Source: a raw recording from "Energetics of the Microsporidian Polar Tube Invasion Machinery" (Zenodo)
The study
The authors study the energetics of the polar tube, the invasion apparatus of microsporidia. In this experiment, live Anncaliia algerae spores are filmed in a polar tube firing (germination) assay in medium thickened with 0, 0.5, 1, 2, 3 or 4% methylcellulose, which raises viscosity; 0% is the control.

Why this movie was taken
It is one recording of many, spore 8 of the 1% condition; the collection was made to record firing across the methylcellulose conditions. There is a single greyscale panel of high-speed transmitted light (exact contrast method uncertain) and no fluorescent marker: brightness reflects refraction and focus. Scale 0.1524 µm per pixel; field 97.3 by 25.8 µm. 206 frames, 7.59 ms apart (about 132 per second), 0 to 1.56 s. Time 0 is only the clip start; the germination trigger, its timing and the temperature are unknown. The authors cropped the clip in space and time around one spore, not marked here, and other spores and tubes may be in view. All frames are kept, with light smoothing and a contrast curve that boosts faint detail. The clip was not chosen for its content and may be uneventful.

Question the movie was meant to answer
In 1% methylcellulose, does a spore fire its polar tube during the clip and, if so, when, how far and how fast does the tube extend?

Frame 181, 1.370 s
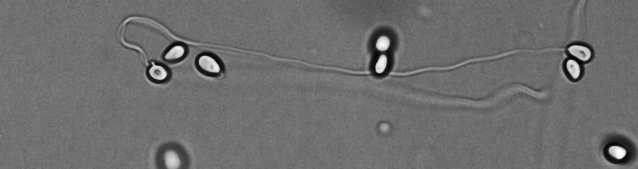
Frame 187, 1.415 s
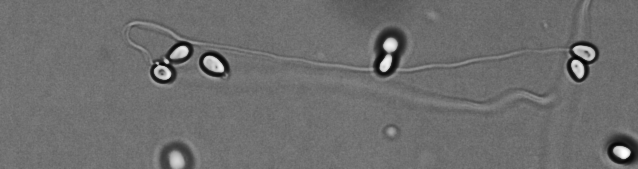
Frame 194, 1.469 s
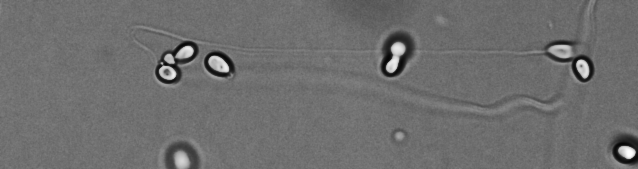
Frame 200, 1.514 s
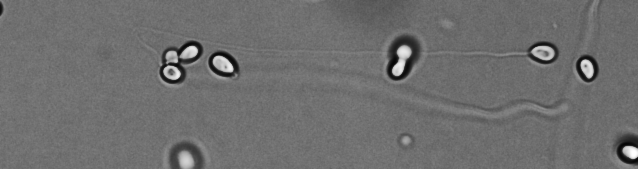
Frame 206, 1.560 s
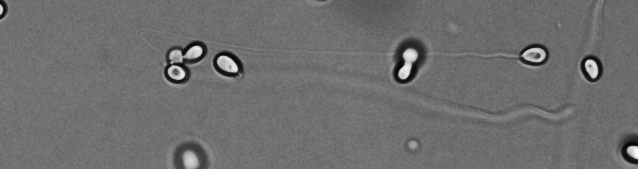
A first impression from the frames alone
Tube recoils as the probable sporoplasm emerges and rips the fired spore off its resting place. A drop appears at the tube's far end from about 1.40 s. The tube then loses its waves, becomes thin and faint, and pulls the fired spore free at about 1.46 s (over 500 µm/s at first). Total shortening is about 12 µm, some of it slack. Rapid shortening after sporoplasm release is already described for A. algerae (PMC10468886). What is unusual here is that the spore is held until it suddenly breaks loose, so tension loads and releases and becomes a natural force probe. The order (drop, slack loss, detachment, slower creep) suggests a tube wall stretched by pressure or cargo that recoils elastically. The drop's join to the tube is not resolved, so delivery is inferred.

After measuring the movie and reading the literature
Emptied polar tube shortens and yanks spore loose
In one filmed event, as a microsporidian parasite appeared to empty itself through its long injection tube, the tube faded, straightened and shortened, and the spent spore broke from its resting place and was dragged about 10 µm along it.

Limits first. This is one detachment in six movies (0 of 5 others), and a single elastic relaxation, the simplest form of the proposed mechanism, came out against the data. True length in depth, identity of the drop, adhesion and local viscosity could not be tested.

A microsporidian spore fires a long hollow tube and then sends its living contents through it. Here the upper right-hand spore fires leftward past a group of spores. From frame 185 (1.40 s) a bright drop appears between the left-hand spores, where the tube tip was last seen, and grows. Within one or two frames the tube begins to fade, from about 28 to 11 grey levels by frame 193, and its sag pulls straight. The fired spore creeps 0.1 µm, then jumps 4.3 µm in one frame interval (at least 556 µm/s) and travels 9.7 µm by the end. The spore it touched stays within 0.02 µm, so flow and stage drift are excluded; another neighbour shifts 0.10 µm. Projected tube length falls 12-13 µm, about 17%, most of it after release; between frames 188 and 193 it was flat. Projection or defocus could bias the length, but not create the spore's jump.

That tube tension pulled the spore off is well supported for this event. That emptying caused it is likely but inferred. Elastic recoil is untested: after release the spore slows with a time constant near 10 ms, then surges twice more, as friction on the glass or uneven contraction might produce. Contrast nearest the spore rose after release, which simple thinning does not predict.

Other clips are mixed. A drop forms in 4 of 5, with fading in 3 of 5, one judged by eye. In 2% spore 5 the drop sits visibly at the tip, contrast falls from 36 to 13, and the spore shifts 1.0-1.3 µm toward the tip. But in 1% spore 5 the spore moves only 0.05 µm, and 1% spore 11 shows a drop without obvious fading. 1% spore 2 shows neither.

The source paper's searched passages do not discuss this. The nearest paper opened, PMC7526891, reports shortening after cargo release, 24% in E. hellem and 3% in A. algerae, with segments contracting at different times; PMC10931468 already proposes a wall that stretches with cargo and contracts afterwards. What remains is one A. algerae tube shortening well beyond that mean and tearing its spore loose. I did not find that in print, but the 1992 paper most likely to mention it was unavailable.

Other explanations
(1) Flow or stage movement, under 2%. Against: touching neighbour within 0.02 µm while the spore goes 4.3 µm in one frame along the tube.
(2) Collision or push by the neighbour or the second tube, about 2%. Against: nothing visible touches it and the tube is straight just before.
(3) Projection: the tube tilts or defocuses rather than shortens. About 8% as main cause of the length change. For: the distal loop fades and depth is unknown. Against: the spore stays in focus and moves 9.7 µm laterally; a taut tube nearly straight in the image before release. The spore jump itself cannot be made by projection.
(4) Tube drawn back into the spore, about 10% as contributor. Segment lengths are read at fixed positions, so where it shortened is undetermined.
(5) Drop belongs to a neighbouring spore, about 7%. For: the join is hidden. Against: timing with fading, and the visible tip drop in 2% spore 5.
(6) Fading is focus change, not emptying, about 12%. For: contrast near the spore behaves differently. Against: neighbours keep their look while the tube fades in about 0.06 s, and the same occurs with the drop in 2 measured clips.
(7) Later surges: stick-slip on the glass or asynchronous segments; undecided.

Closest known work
Nearest opened: PMC7526891 (passages). E. hellem tubes shorten 24% by 3 s after cargo ejection, A. algerae 3%, E. intestinalis 5%; waves decrease as cargo emerges; the S6 video legend says segments of the E. hellem tube contract at slightly different times. Same: shortening and loss of waves after cargo. Left as new: about 17% projected shortening in one A. algerae tube within about 0.16 s, with the spore torn loose and dragged. It credits Frixione et al. 1992 (not openable here) with rapid shortening in A. algerae.
PMC10468886 (opened, passages): review; the tube rapidly shortens once sporoplasm is released; elastic tube. No spore detachment in the passages.
PMC10931468 (opened, passages): V. necatrix; tube shortens after cargo emergence, wall stretches with cargo and contracts after ejection, likened to recoil. Already states the first reader's mechanism; no spore dragging in the passages.
PMC10865828 (opened, passages): N. bombycis; tubes 80-110 nm empty, 120-205 nm with vesicles; compatible with fading on emptying.
PMC10381864 and PMC7040029 (opened, passages): PTP1 elasticity only.

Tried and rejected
First tracker lost the fired spore at the jump; redone in a check. Automatic ridge tracing jumped between spores or detoured around the mid-field spores, inflating lengths; replaced by waypoints and a straight bridge. Left-side tube height in a check is noisy from frame 192 and was not used. Right-side contrast in a check after release (up to 37) is not used as evidence: the moving spore nears the fixed columns. Contour of 1% spore 5 (45.9 to 46.8 µm, no shortening) used fixed end points, so it neither supports nor refutes shortening. Localising shortening by segment: not interpretable. Single-exponential elastic constant (10 ms, frames 194-198): rejected because of later surges. Contrast beyond 15 µm from the spore is contaminated by the mid-field spores. First draft's fixed order 'drop then fading' narrowed to simultaneous within 1-2 frames.

